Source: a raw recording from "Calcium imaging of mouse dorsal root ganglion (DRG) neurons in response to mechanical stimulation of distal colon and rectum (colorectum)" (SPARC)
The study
The authors remove mouse colorectum with spinal nerves and dorsal root ganglia (DRGs) attached, keep them in warm Krebs solution, and image ganglion neurons while stimulating the colorectum mechanically (distension, mucosal shear) and chemically. They aim to characterize afferent chemosensitivity and locate the neurons among the DRGs.

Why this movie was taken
It is one of many recordings, across animals, spinal levels and stimuli, collected to find responding neurons. This is the T13 DRG of a male, 9.4 weeks, saline group. The stimulus, read from the file name, is probably graded distension (15 to 60 mmHg); onset times are not recorded. VGLUT2 sensory neurons express GCaMP6f (brighter when calcium rises); only a small share of a ganglion's neurons serve the colon. Top: widefield fluorescence, reduced in size. Bottom: same field, aligned, showing each spot's rise over baseline relative to its surroundings (black none, white 4%), lightly smoothed; it hides whole-field changes, and focus shifts, movement or debris can light it up. 175 frames, 0 to 34.8 s, about 0.2 s apart, one in 20 of 3500 kept, so brief events can be missed. Scale not recorded; the record's frame rate does not fit this file.

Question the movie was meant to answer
Do any neurons in this ganglion change calcium during the recording, and if so, which, when and for how long?

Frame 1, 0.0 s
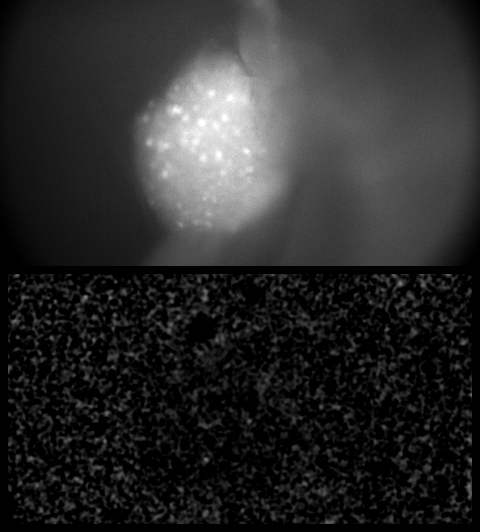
This thoracic ganglion houses the cell bodies of sensory neurons, each sending one axon branch to the periphery and another into the spinal cord. Its colonic afferents end in the gut wall, where stretch opens mechanosensitive channels. If the endings reach threshold, spikes travel up the nerve and can invade the soma, where voltage-gated calcium channels admit calcium and GCaMP6f brightens. In the same kind of preparation at lumbosacral levels, one spike usually lifts GCaMP6f by more than 3%, the signal returns to baseline in 1 to 2 s, and spikes closer together than that sum (PMC6513768). The probable distension series would test which cells, if any, are tuned to colorectal stretch. Since most neurons here serve skin, muscle or other viscera, few responders are expected.

The ganglion now appears largely at rest. Dozens of somata stand out against a diffuse glow from out-of-focus neurons and fibres, but steady brightness reflects indicator level, resting calcium and depth, not firing. Two faint points, one toward the lower pole and one on the nerve-trunk side, barely clear the noise. One patch at the ganglion's tapered upper pole, several somata wide, sits below its baseline. If the baseline is drawn from the whole recording, this could be a neuron that is only quieter now, blurred because it lies out of focus; tissue shift or debris is the alternative, and one moment cannot separate them.

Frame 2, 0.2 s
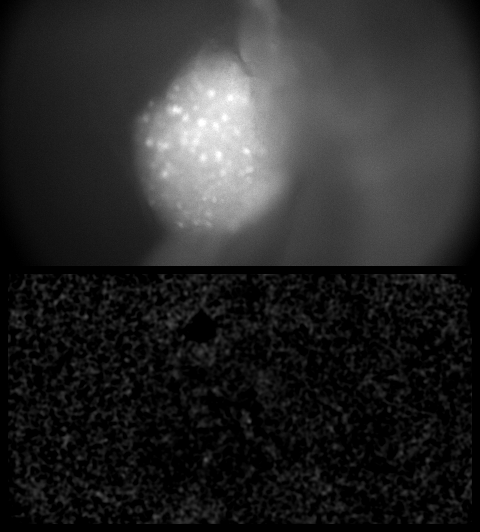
The ganglion's neurons remain quiet over this fifth of a second: the same somata keep essentially the same GCaMP6f brightness, and none shows a convincing new calcium rise. Two faint soma-sized points, one near a bright neuron on the ganglion's nerve-trunk side and one toward its lower pole, barely exceed the noise and are, if anything, weaker than at the start. Cells clearing calcium admitted before the recording began would look like this, but two samples are too few to say, and neither yet counts as a response.

The below-baseline patch at the upper pole persists with a sharper outline, and a weak, diffuse rise now borders it on the ganglion side. That border need not be a real gain: each spot is scored against its surroundings, so tissue beside a dark patch looks slightly bright. The ganglion itself holds still, which gives no support to displacement; a neuron with lower calcium than its baseline remains possible. Without a known onset time, this silence could mean no stretch yet, or stretch too weak to recruit these cells.

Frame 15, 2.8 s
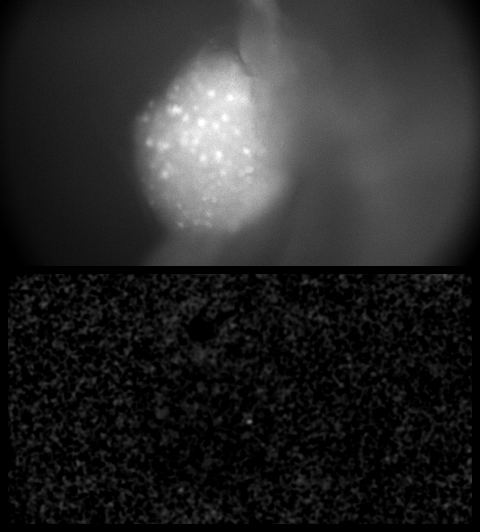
One neuron on the nerve-trunk side is probably raising its calcium, while most of the ganglion stays quiet. The faint point noted there earlier sank toward the noise by about 2 s, then climbed from 2.2 s to become the brightest compact spot in the change map by 2.8 s, just beside a bright soma. The rise is about 1.5% of local brightness, so one or a few spikes in a small cell seen through out-of-focus glow would fit. The bright soma next to it stays put and the other bright somata show no matching edge signals, so movement is a poor explanation. If it is firing, stretch or spontaneous activity could be the cause.

The lower-pole point has faded steadily over about 2.5 s instead of flickering, so it may have been a neuron clearing calcium from before the recording, not plain noise. The upper-pole patch stays dark relative to its baseline, but in the fluorescence itself the cell there has gained about 1% over the past second. That is barely above the noise; if it continues, the patch is a neuron beginning to brighten.

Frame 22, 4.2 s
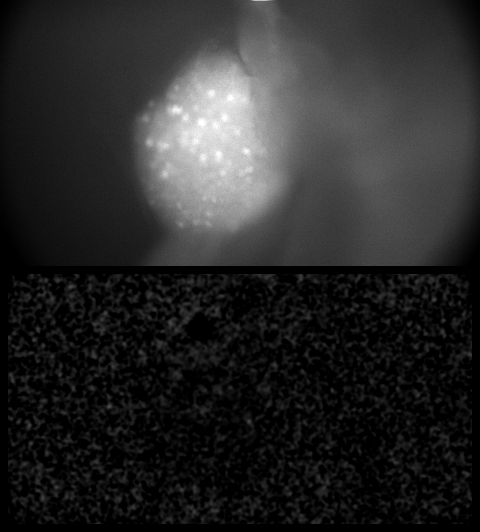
The candidate neuron on the nerve-trunk side is clearing its calcium slowly instead of building on it. Its spot weakens after 2.8 s, holds at roughly two thirds of its peak from 3.2 to 4.0 s, and is still faintly visible at 4.2 s. A small calcium load extruded and buffered over 1 to 2 s is what GCaMP6f reports in these somata after one or a few spikes; an extra spike or two could explain the shoulder. The decline in place, with the neighbouring bright soma unmoved, makes a brief firing event probable, though it is small. It gives no sign of the sustained firing that a slowly adapting stretch afferent would be expected to show during held distension.

The upper-pole cell continues to brighten, now about 2% above its level at the start, although it still lies below its baseline and so looks dark in the change map. A steady gain confined to one place while the ganglion stays still points toward slowly rising calcium in one neuron. No other soma shows a rise that persists from frame to frame.

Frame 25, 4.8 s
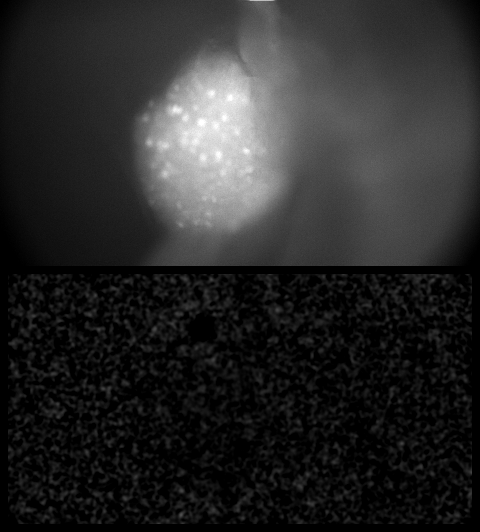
The candidate on the nerve-trunk side has almost finished clearing its calcium, fading from a faint smear at 4.2 s to near the noise by 4.8 s, with no second rise. From onset to recovery the event took about 2.5 s, long enough for pumps and buffers to remove the load of one or a few spikes.

The upper-pole cell keeps brightening slowly and is now about 3% above its starting level, so the patch that looks dark is a neuron still below a baseline it is climbing toward. Its outline and faint border vary slightly between frames because the signal there is being compared with noisy surroundings; the tissue itself does not move measurably. A rise this slow, over seconds, would fit low-rate firing whose calcium sums from spike to spike, or calcium entering without spikes.

No other soma holds a rise from one frame to the next, so nothing suggests that colonic stretch is recruiting a group of afferents.

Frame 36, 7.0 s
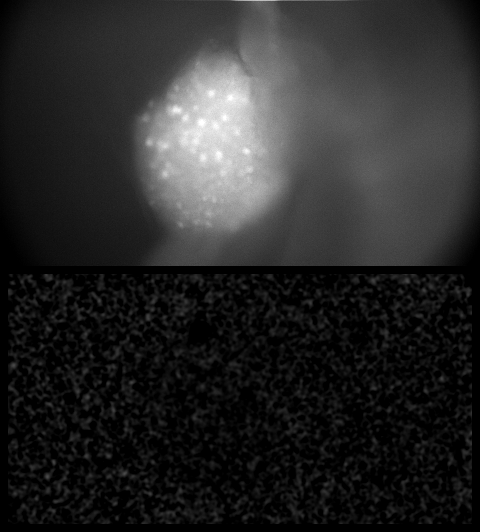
The upper-pole neuron is raising its calcium faster, while the rest of the ganglion stays at rest. Its fluorescence climbs from about 3% to 7% above its starting level between 4.8 and 7.0 s. In the change map this appears only as the below-baseline patch becoming smaller and less distinct, with the weak rise around it fading too. The gain is centred on one cell at the ganglion's edge and blurs outward evenly, as expected for a soma slightly out of focus; neighbouring somata keep their brightness and sharpness, so tissue settling or refocusing does not explain it. Accelerating spike discharge, with each spike adding calcium before the last load is cleared, would produce such a ramp. So would slow calcium entry without spikes, which the movie cannot exclude.

The earlier candidate on the nerve-trunk side shows no second rise, and no other soma holds one. If distension is under way, this one neuron may be following it; if not, its activity is spontaneous. Single spikes elsewhere could still be missed if they are small.

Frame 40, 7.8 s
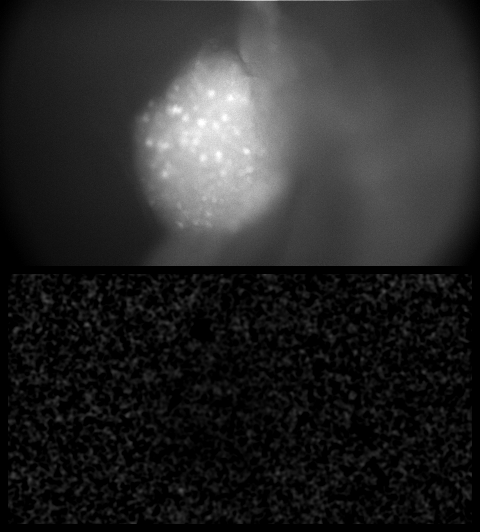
The upper-pole neuron continues its calcium ramp, reaching about 10% above its starting level by 7.8 s. Because it is still below its baseline, it shows only as a shrinking dark patch at 7.2 to 7.8 s, smaller but distinct; what shrinks is the gap between the cell and a baseline set by brighter moments. The ramp has steepened to more than 3% per second, which favours increasing influx into one cell over a settling of the tissue, since settling should slow with time.

The other neurons remain at rest, with no return of the earlier nerve-trunk candidate. At 7.8 s a faint compact point stands out at one of the bright somata at the lower pole, on the side away from the trunk. It is a different cell from the faint lower-pole point of the first frames, and it has hovered just above the noise on and off since the start. It therefore counts only as a place to watch: a real GCaMP6f transient should rise clearly and then fade.

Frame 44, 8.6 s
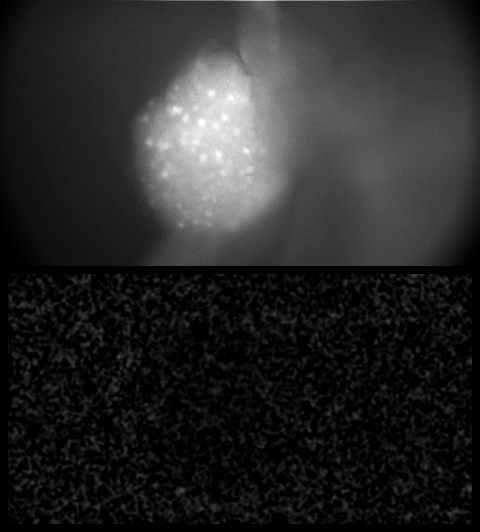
The upper-pole neuron is still loading calcium, at about 13% above its starting level by 8.6 s and gaining roughly 4% per second. Its dark patch in the change map is now small because the cell has nearly climbed back to its baseline. No other structure around it changes, so one cell's calcium is the simplest explanation.

One neuron at the lower pole, away from the trunk side, may be holding its calcium very slightly above baseline. The faint point at that bright soma persists from 7.8 to 8.6 s without clear growth. A spike should have lifted it sharply and begun to fade over 1 to 2 s. A weak, flat signal would instead fit slightly raised resting calcium, or a slow drift in the brightness of a cell at the ganglion's dim margin. Steady growth would favour firing.

No other soma holds a rise, so no group of stretch afferents is visibly recruited.

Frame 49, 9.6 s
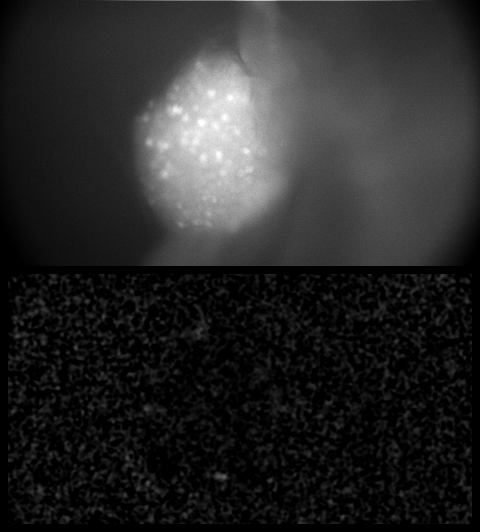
Two neurons are now active: the upper-pole cell nears the top of its calcium ramp, and a lower-pole cell starts to fire. The upper-pole neuron reaches about 18% above its starting level at 9.6 s. It crosses its baseline at about this time, so the change map turns from a dark patch to a faint, arc-shaped rise at the same site. Loss turning into gain in place reflects one continuous increase in one cell, not tissue moving back and forth.

At the lower pole, on the trunk side, a compact spot emerges from 9.4 s and is the brightest in the map at 9.6 s. A rise of nearly 2% of local brightness within 0.2 s fits the first spikes of a discharge; decay or growth in place would confirm it. A weaker point at a bright soma on the far margin is too faint to call.

A diffuse rise outside the lower far margin at 9.0 to 9.2 s, followed by a dark patch beside it at 9.4 s, changes too quickly and is too broad for a soma. Since the ganglion does not move measurably, something drifting through the bath explains it best. The earlier faint lower-pole point has faded without growing.

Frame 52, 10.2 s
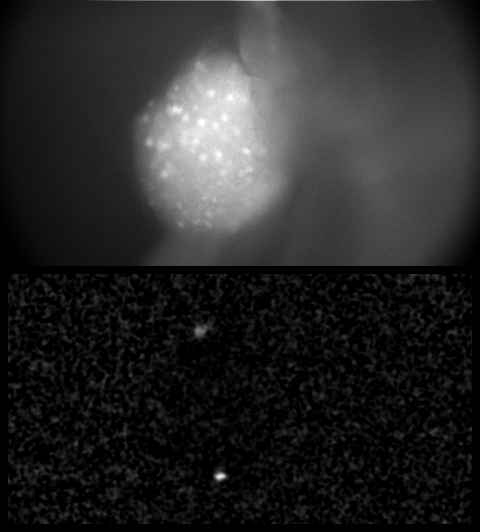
One neuron at the lower pole, on the trunk side of its cluster, is now very probably firing. Its compact signal strengthens at every step from 9.4 s and nears the 4% ceiling by 10.2 s, with no decline yet. GCaMP6f reaches its peak quickly after a single spike, so a climb lasting 0.8 s suggests repeated spikes admitting calcium faster than the soma clears it. Neighbouring somata show no matching gain, and the ganglion holds still, so an edge artifact is unlikely.

The upper-pole neuron completes its ramp. In the change map it seems to appear suddenly, condensing from the faint arc into a soma-sized spot by 9.8 s, but its fluorescence has been climbing for several seconds and now levels off at about 19 to 20% above its starting value, so that influx and clearance are coming into balance. The two cells therefore do not start together: the lower one begins some seconds after the upper one was already loading calcium. The weak far-margin candidate has faded. Distension rising through two thresholds could recruit cells in sequence, though that is a guess.

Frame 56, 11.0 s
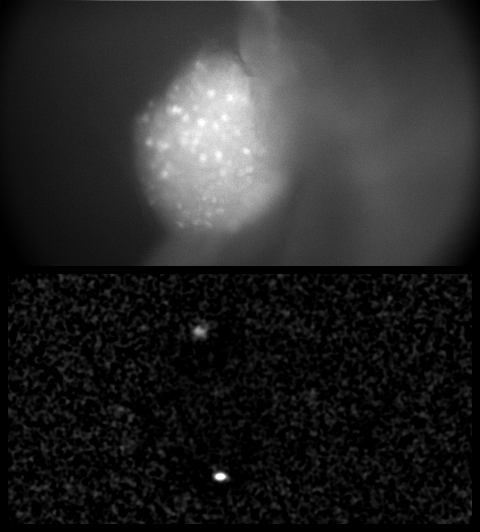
The lower-pole neuron is very probably still firing. Its calcium signal does not fall back and reaches the 4% ceiling, where its peak is clipped in the change map; in the fluorescence itself it climbs in steps to about 7% of local brightness at 11.0 s. Calcium influx therefore still outpaces clearance. Now about 1.5 s old, the rise makes one soma newly visible while its close neighbours stay flat, which argues against bulk tissue movement. A slowly adapting afferent under rising or held stretch would behave this way, but ongoing discharge unrelated to the gut is also possible.

The upper-pole neuron holds its calcium at about 20% above its starting level, the largest change in the ganglion. The light it has gained extends evenly around the soma with no matching loss nearby. Refocusing or displacement would only redistribute light, so a true gain favours high calcium, kept up by sustained firing or by slow clearance. Faint patches along the far margin, at 10.6 s and elsewhere at 11.0 s, do not persist in place. No third neuron has clearly joined.

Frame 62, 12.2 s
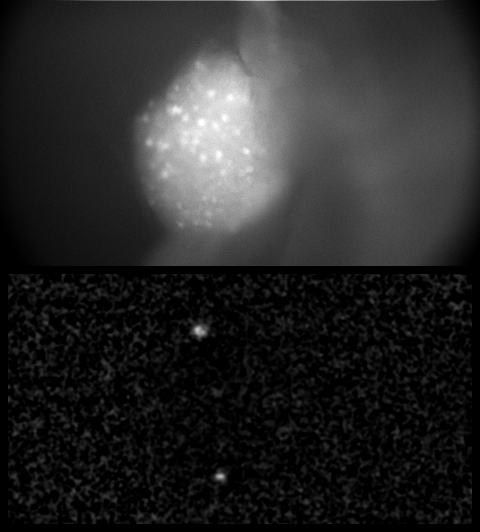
The lower-pole neuron is now clearing its calcium. Its signal stays clipped in the change map until about 11.4 s, but the fluorescence already falls from 11.2 s, halves by about 12.0 s and is well below the ceiling by 12.2 s, though still above the noise. A smooth fall in place with a time constant of a little over a second fits GCaMP6f recovery in these somata once firing stops or slows sharply, with pumps and buffers outpacing influx. This rise and decay at one soma, lasting over 2.5 s so far, makes a multi-spike discharge very likely. The ending could reflect adaptation to stretch, release of pressure or the close of a spontaneous burst.

The upper-pole neuron does not follow: it holds its plateau, about 20% above where it started. These separate time courses rule out one shared tissue movement. Sustained firing could balance influx and clearance there, or the cell may be clearing a large calcium load very slowly. A faint patch along the far margin fades by 11.6 s, and no third neuron clearly joins.

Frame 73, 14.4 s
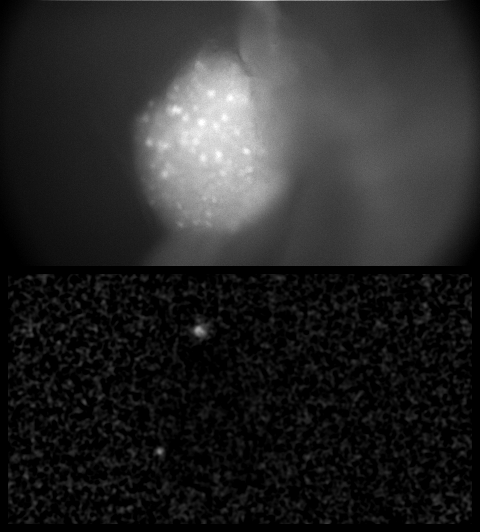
The lower-pole neuron finishes clearing its calcium while two other neurons begin to fire in brief pulses. The first cell's signal shrinks in place from 12.2 s, is weak by 13.2 s and is lost in the noise by about 14.2 s. The detectable event lasted nearly 5 s, with a decline of about 3 s, longer than the 1 to 2 s recovery after a single spike in such somata (PMC6513768), so firing probably tapered off or a large load cleared slowly.

A separate neuron lies two to three soma widths nearer the lower pole. It brightens at about 13.0 s and again at 13.8 s, fading to noise by 14.6 s or just before. Its position differs clearly from the first responder, whose remnant is visible beside it, so a neighbour is active.

On the margin away from the nerve trunk, a neuron beside a bright soma gives a pulse at 13.0 s, clears most of it by 13.8 s and rises again to a compact peak at 14.4 s. Rise, decay and return in one place make it a probable responder.

The upper-pole neuron keeps its plateau at about 20% above its starting level, so its calcium is still held high.

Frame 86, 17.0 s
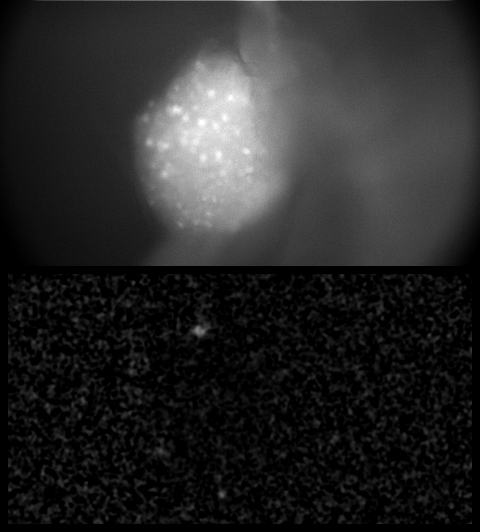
A neuron on the margin away from the nerve trunk is very probably firing in brief, separate pulses. Its compact signal at 14.4 s falls to less than half by 15.0 s, returns sharply in the same place at 15.6 s, declines to about a third by 16.8 s and is rising again at 17.0 s. With the pulse at 13.0 s, events recur every 1.2 to 1.8 s, and each begins before the last has fully cleared. Single spikes or short bursts would look like this, since GCaMP6f in these somata needs 1 to 2 s to recover and sums above about 0.5 Hz (PMC6513768).

The second lower-pole neuron, nearer the pole than the strong early responder, also fires again. It peaks at 15.6 s, dips only partly, peaks higher near 16.6 s and dims by 17.0 s. The first responder stays near rest, so this is its neighbour's activity.

The upper-pole neuron keeps its plateau, only slightly dimmer at 17.0 s and still about 19% above its starting level. These unmatched time courses argue against one common movement, but do not show that stretch drives any of the cells.

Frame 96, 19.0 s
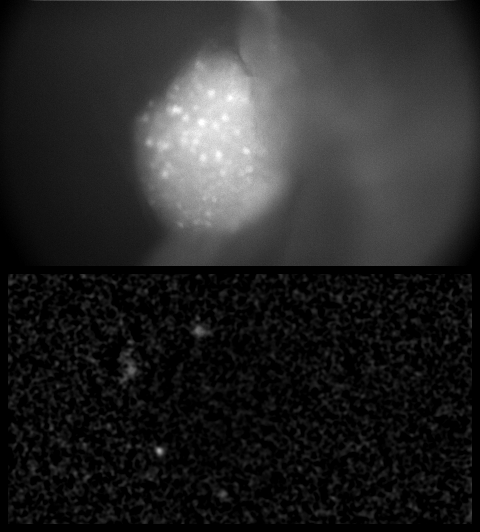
The neuron on the margin away from the nerve trunk is firing in repeated pulses that are beginning to sum. Its signal peaks at 17.4 s, falls by a little over half by 18.0 to 18.2 s, then climbs in the same place to its strongest peak yet at about 18.8 s. Including the one at 13.0 s, this makes five pulses at intervals of 1.2 to 1.8 s. Between them calcium no longer returns to rest, so a new spike or short burst arrives before the last load is cleared. Such recurrence fits low-rate discharge, whether spontaneous or stretch-driven.

The lower-pole neighbour fades through 17.4 s, is lost in the noise at 18.0 s, fires again with a peak at 18.6 s and is dimming at 19.0 s. Its pulses sometimes coincide with those of the far-margin cell and sometimes do not, so the two are not locked together. The upper-pole neuron keeps its plateau, slightly lower but still nearly 19% above its starting level.

At 19.0 s a diffuse patch, larger than a soma, appears along the upper part of the far margin. Passing debris explains it better than one neuron's calcium.

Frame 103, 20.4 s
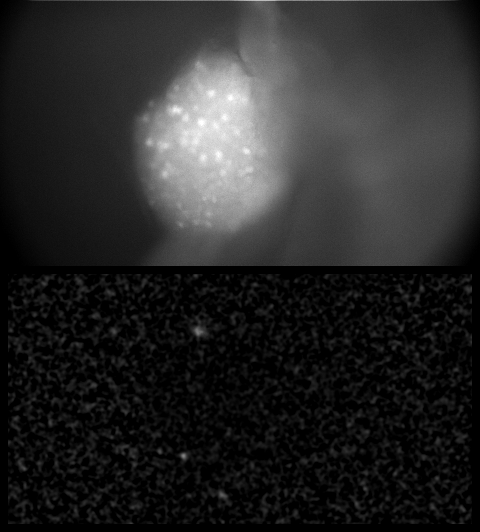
A fourth pulsing neuron starts to fire while the far-margin neuron is still clearing its calcium. The far-margin cell's strongest pulse fades in place from 19.0 s, with a slow shoulder at about 19.6 to 20.0 s, and only a faint remnant is left by 20.4 s. Recovery over about 2 s, slower than after its earlier pulses, fits the larger summed load. From 20.0 s a separate soma-sized point emerges several cell widths toward the ganglion's interior and sharpens by 20.4 s. The far-margin cell's remnant stays in place, so its signal has not simply moved. The new site holds only a dim soma, perhaps one with little indicator or lying below focus; in-place decay would support a transient.

The lower-pole neighbour dims by 19.4 to 19.6 s, rises again from 19.8 s, peaks near 20.2 s and is dimming by 20.4 s, supporting recurrent short bursts independent of the far-margin cell. The upper-pole plateau continues.

The diffuse far-margin patch disappears within 0.4 s, faster than expected for GCaMP6f decay, which favours debris.

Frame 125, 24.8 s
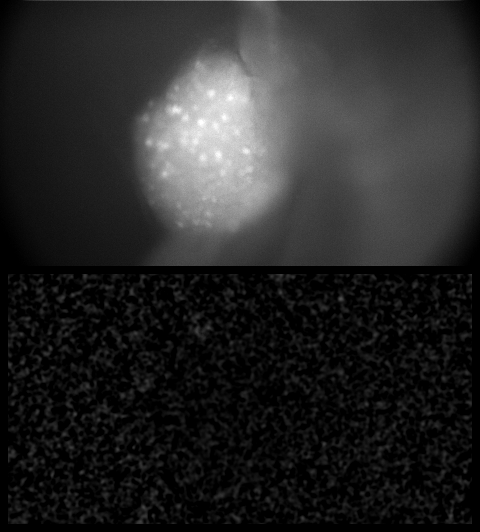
The far-margin neuron and its interior neighbour are very probably both firing, independently of each other. The interior cell peaks at about 20.8 s and decays in place over roughly 1.5 s, as expected after a short burst. As it dims, the far-margin cell brightens again by 21.2 s, peaking at 21.4 s; at 21.8 s this cell still glows and the interior one is nearly dark. This is the far-margin cell's sixth pulse since 13.0 s. By 22.6 s the interior cell is lost in the noise and the far-margin cell nearly so. It then shows no clear pulse through 24.8 s, its longest pause since it began, so whatever drove it may have ebbed.

The lower-pole neighbour pauses from about 21.4 s, then fires again: a compact signal rises at 24.0 s, peaks at 24.2 s at its usual place and is fading by 24.8 s. Its drive has therefore not ended along with the far-margin cell's.

The upper-pole neuron spreads and dims in the change map until it is barely visible at 24.8 s, but its fluorescence is still about 18% above its starting level. It has only drifted down near the map's baseline, so its calcium remains high and is falling very slowly.

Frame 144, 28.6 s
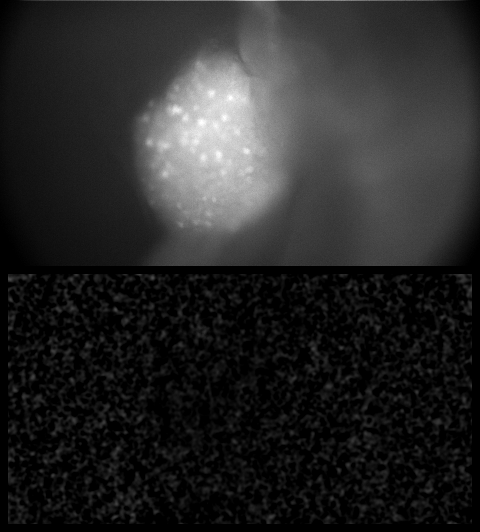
The ganglion is returning to quiet after one more brief burst at the lower pole. The neighbour of the early strong responder, the cell nearer the pole, rises from 25.2 s, peaks at 25.6 s with its largest signal so far, has halved by 26.0 s and is near the noise by 26.8 s. Its position matches all its earlier pulses, beginning at 13.0 s, and not the strong responder's. Clearance within about 1 s fits one or a few spikes and a small calcium load, far less than in the roughly 5 s discharge next to it. No further pulse follows through 28.6 s.

The upper-pole neuron flickers near its baseline in the change map and sinks into the noise by 28.6 s. Its fluorescence, however, stays about 17 to 18% above the starting level, so it has not returned to rest; calcium is declining only slowly. Thin streaks beside it at 26.0 and 26.8 s are faint and do not track its brightness.

The far-margin neuron and its interior neighbour show no clear new pulse. Falling pressure, adaptation or the end of spontaneous bursting could each explain this quiet.

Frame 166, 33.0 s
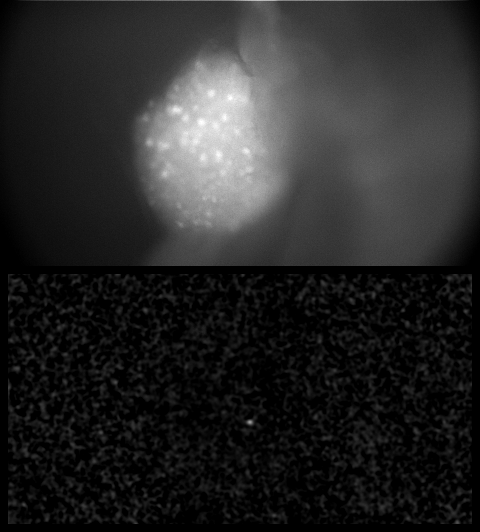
A neuron on the nerve-trunk side has just begun to fire, breaking about four seconds in which no new pulse appeared. From 28.6 through 32.4 s no soma rises clearly above the noise. A compact signal then emerges beside a bright soma about midway along that flank: faint at 32.6 s, visible at 32.8 s and sharp at 33.0 s. That onset fits GCaMP6f reporting several spikes in quick succession. The bright soma touching it does not change, and bright somata elsewhere show no matching edges, so movement is an unlikely cause. Decay in place, or further growth, over the next second would support firing.

The signal lies at the same spot, to within a small fraction of a soma width, as the weak event at 2.8 s, so the same neuron was very probably active then too.

The lower-pole, far-margin and interior cells remain quiet, and the upper-pole neuron stays on its slowly declining plateau. An event recurring in one cell about 30 s apart fits sparse spontaneous firing at least as well as renewed stretch.

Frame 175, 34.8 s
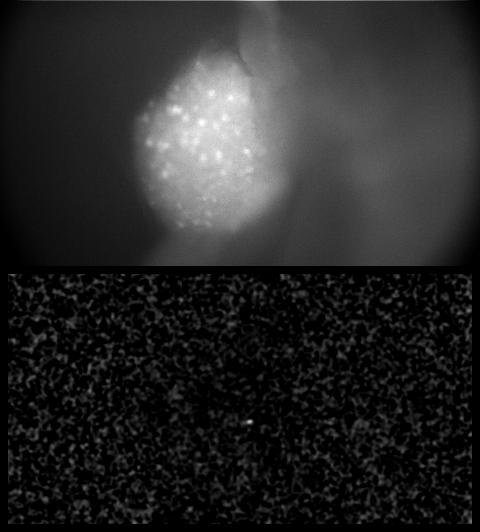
The neuron on the nerve-trunk side is very probably still firing as the recording ends. Its compact signal stays at the same place after 33.0 s, holds level to 33.4 s, then climbs to its strongest at about 34.4 s, near 4% of local brightness, and is smaller but distinct at 34.8 s. A single short burst should have begun to decay well within this 1.8 s, so repeated spikes replenishing and adding to the calcium fit better. The bright soma beside it does not change and the ganglion holds still, which argues against an edge artifact, but the recording stops before any full recovery can be seen.

The other pulsing cells stay quiet; a faint diffuse patch toward the far margin is too weak to call, and noise is higher at 34.8 s.

Overall, both lower-pole cells, the far-margin cell and the interior cell are well-supported responders, each rising and recovering in place. The upper-pole neuron has the largest change, still about 16% above its starting level, though its slow course leaves the mechanism open. This last neuron is very probable. Their staggered timing, without known stimulus times, does not show that stretch drove them.

